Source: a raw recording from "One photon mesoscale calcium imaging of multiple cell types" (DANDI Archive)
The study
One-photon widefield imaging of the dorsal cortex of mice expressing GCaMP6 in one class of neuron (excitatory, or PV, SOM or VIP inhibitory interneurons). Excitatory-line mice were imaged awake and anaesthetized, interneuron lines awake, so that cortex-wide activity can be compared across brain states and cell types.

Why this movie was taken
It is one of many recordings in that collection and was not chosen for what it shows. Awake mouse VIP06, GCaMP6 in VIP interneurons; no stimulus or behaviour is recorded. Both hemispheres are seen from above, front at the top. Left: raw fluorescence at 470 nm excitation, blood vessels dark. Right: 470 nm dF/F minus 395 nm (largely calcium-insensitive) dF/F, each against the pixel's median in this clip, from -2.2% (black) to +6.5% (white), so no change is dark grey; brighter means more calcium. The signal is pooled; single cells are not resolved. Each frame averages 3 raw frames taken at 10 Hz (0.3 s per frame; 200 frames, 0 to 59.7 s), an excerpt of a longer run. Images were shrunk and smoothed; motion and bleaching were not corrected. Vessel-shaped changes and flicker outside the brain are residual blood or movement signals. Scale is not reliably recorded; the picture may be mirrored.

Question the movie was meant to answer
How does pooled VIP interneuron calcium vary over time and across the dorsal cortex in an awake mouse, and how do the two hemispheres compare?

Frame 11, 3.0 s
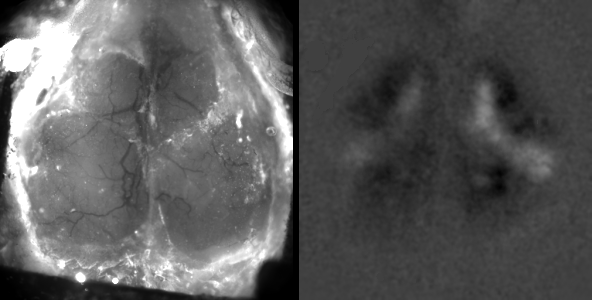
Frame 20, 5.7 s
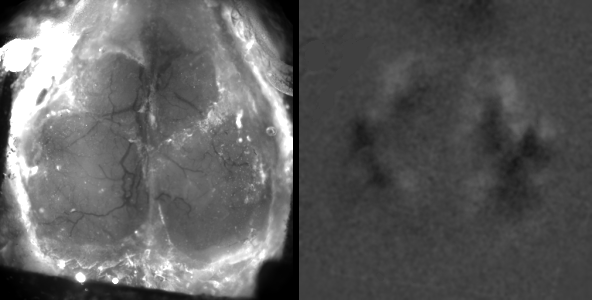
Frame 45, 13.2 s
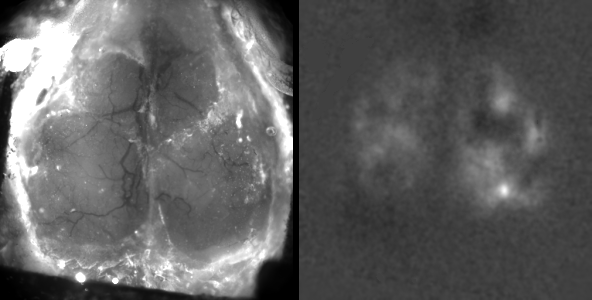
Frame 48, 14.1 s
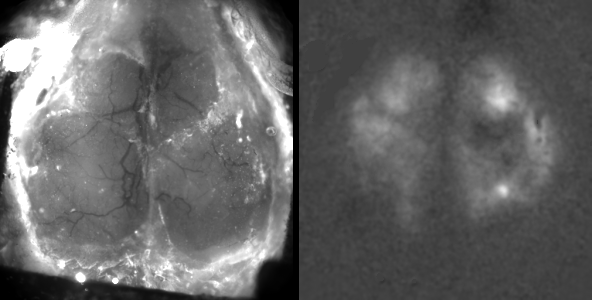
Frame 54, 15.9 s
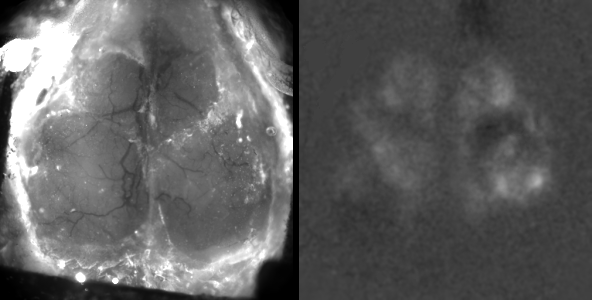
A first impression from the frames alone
Two adjacent frontal VIP domains repeatedly take opposite signs and swap them. Seen: medial frontal VIP calcium is high beside a low lateral frontal zone at 3.0-3.3, 23.4, 32.4, 45.3 and 58.8 s. The relation reverses at 35.7 and 57.9 s, and weakly at 5.7 and 11.7 s, when an anterolateral strip is active beside low medial frontal cortex. The notes describe these events singly, not as one recurring switch. Established: VIP and SOM cells inhibit each other, and medial and anterolateral motor areas serve different body parts and inputs. Inference: there may be a push-pull arrangement in which disinhibition is granted to one motor territory while withheld from its neighbour, or two movement types with separate inputs. No global-signal regression is described, so that processing step is an unlikely source of the opposition. Both domains are jointly high at 14.1 s and jointly low at 1.5 s, so the opposition rides on a shared signal.

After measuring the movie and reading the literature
Two frontal areas vary separately; opposition unproven
In one mouse, inner and outer frontal cortex sometimes show opposite VIP-cell calcium signals, but in neither hemisphere more often than chance at the regions tested, so they look like two separate, already known territories rather than a proven push-pull switch.

First, the tests that came out against the finding or could not be run. Opposition beyond chance, which the claim needs, failed at the chosen regions in 2 of 2 hemispheres and in 0 of 5 other movies. The 395 nm channel alone, the full run, behaviour and SOM cells were not available.

The first reader saw medial and anterolateral frontal VIP calcium take opposite signs and proposed push-pull. The frames are real: 8 of 10 listed frames have opposite signs on the right, for example +2.3/-1.0% at 3.3 s and -1.2/+1.8% at 57.9 s; 5.7 s and 58.8 s do not. Image shift is at most 0.02 px, and 470 nm alone gives the same signs in 11 of 12 frames compared.

The switch is not established. Raw correlation is +0.09 right and +0.33 left. Opposite frames number 66 against 68 in time-shifted copies on the right, and 33 against 48 on the left. Three measurements lean the other way, all on the right: r is -0.30 in the second half (uncorrected p 0.02, after +0.40 in the first); a pixel caudal to the medial region has r -0.20 and 89 opposite frames against 62, but a search-corrected p of 0.64; and partial correlation is -0.31. The left has no negative pixel in that search. Injected opposition of 0.8% is detected, 0.5% is not, so weak or intermittent opposition remains possible (about 13%).

What is seen is a functional border. The pair is less correlated than 99.5% (right) and 95% (left) of equally distant pairs. The anterolateral domain is bilateral (r 0.86), here and in 5 of 5 other movies (0.75-0.96), including PV and excitatory mice, so it is not special to VIP cells. Area names, drivers and mechanism are untested. Scatter would blur a border and could hide opposition; the median baseline makes 'low' relative; a one-minute excerpt gives only 36-40 effective samples.

The nearest opened paper, PMC10764905, describes an anterolateral motor network separate from a medial-plus-somatosensory one in excitatory cells. PMC8285666 reports task-evoked opposite signs in neighbouring frontal areas. The likely source paper, O'Connor 2022, could not be opened.

Best reading, about 80%: two known territories with largely separate drive, whose chance combinations include opposite signs. That the border is sharper in VIP than in excitatory mice is only a lead: three mice against two, one of those anaesthetised, and PV05 is low as well.

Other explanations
1) True push-pull, perhaps intermittent and right-sided. For: second-half r -0.30, the caudal-medial right pixel, right partial r -0.31 to -0.41. Against: first-half r +0.40, search-corrected p 0.64, no negative pixel on the left, not above chance at fixed ROIs in any other movie. A weak effect lies within the confidence interval. About 13%.
2) Median baseline and mean subtraction as a contributor: 'low' is relative to each pixel's clip median, not shown suppression, and regression pushes correlations negative. For: at the fixed ROIs negative values appear only after regression (over the whole clip). Against: opposite signs in 8 of 10 listed frames, and r -0.20 at one pixel, need no regression. It could explain the word 'suppressed', not the spatial pattern.
3) Wave from medial to lateral. For: frames 11-21 and 185-194 pass from medial to rim. Against: flat right lag correlogram; left peak 0.37 with the anterolateral side about 2 frames first. About 5%.
4) Motion or blood. Against: shift at most 0.02 px; 470 nm alone agrees. The 395 nm channel alone is not available. About 2%.

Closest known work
Nearest opened: PMC10764905 (Vafaii 2024; passages read). Same: spontaneous widefield Ca2+ gives a network largely overlapping anterior lateral motor cortex (OC-5) and another spanning medial to lateral areas including somatosensory cortex and the frontal orienting field (OC-4). Differs: excitatory cells, light anaesthesia, group networks. Left as new: only that the same division is visible in VIP cells of awake mice, which the unopened source paper may already show.
PMC8285666 (Esmaeili 2021; passages read): orofacial sensorimotor cortex is transiently suppressed while adjacent secondary motor cortex, including ALM, is excited. Differs: trained task, excitatory indicator, ALM on the excited side.
PMC5328594 (passages read): spontaneous cortical motifs, attributed largely to axonal projections, citing Mohajerani 2013. Not VIP, no such pair.
PMC9687960 (passages read) is a review; Mohajerani 2013 ('alternates between motifs') and Vanni 2017 ('cycling between distinct macroscale functional modules') were seen there as references only, not opened. PMC11156468 (abstract only): medial and anterolateral motor areas differ in a task.

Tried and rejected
470 nm alone: correlations more positive (+0.32, +0.47). High-pass at 5, 10, 20 frames: right -0.07 to -0.05, left +0.03 to +0.18, no hidden fast opposition. Lag correlogram: no fixed-lag wave. Run lists: right medial-high runs start at 3.0, 23.7, 30.3, 49.8, 54.0 s and lateral-high at 6.3, 10.2, 11.7, 34.5, 56.7 s; they resemble a switch, but the frame count is at chance. Global regression not used as main evidence because it favours negative values. Search for the most opposed pixel around each anterolateral ROI, with the search repeated on shifted traces: 0 of 12 hemispheres significant; PV05 search region includes motion edges. A check's earlier maps do show raw negative pixels (main right -0.20; VIP15 right -0.37). Could not be run: 395 nm alone, full run, behaviour, SOM cells.
Display and averaging: pooling over depth and scatter mixes neighbours and would push r positive, so it could hide opposition; averaging 3 raw frames hides anything faster than 0.3 s; the one-minute excerpt leaves about 36-40 effective samples; the median baseline fixes where 'low' begins; clipping is rare (0.35% at black in the main movie).

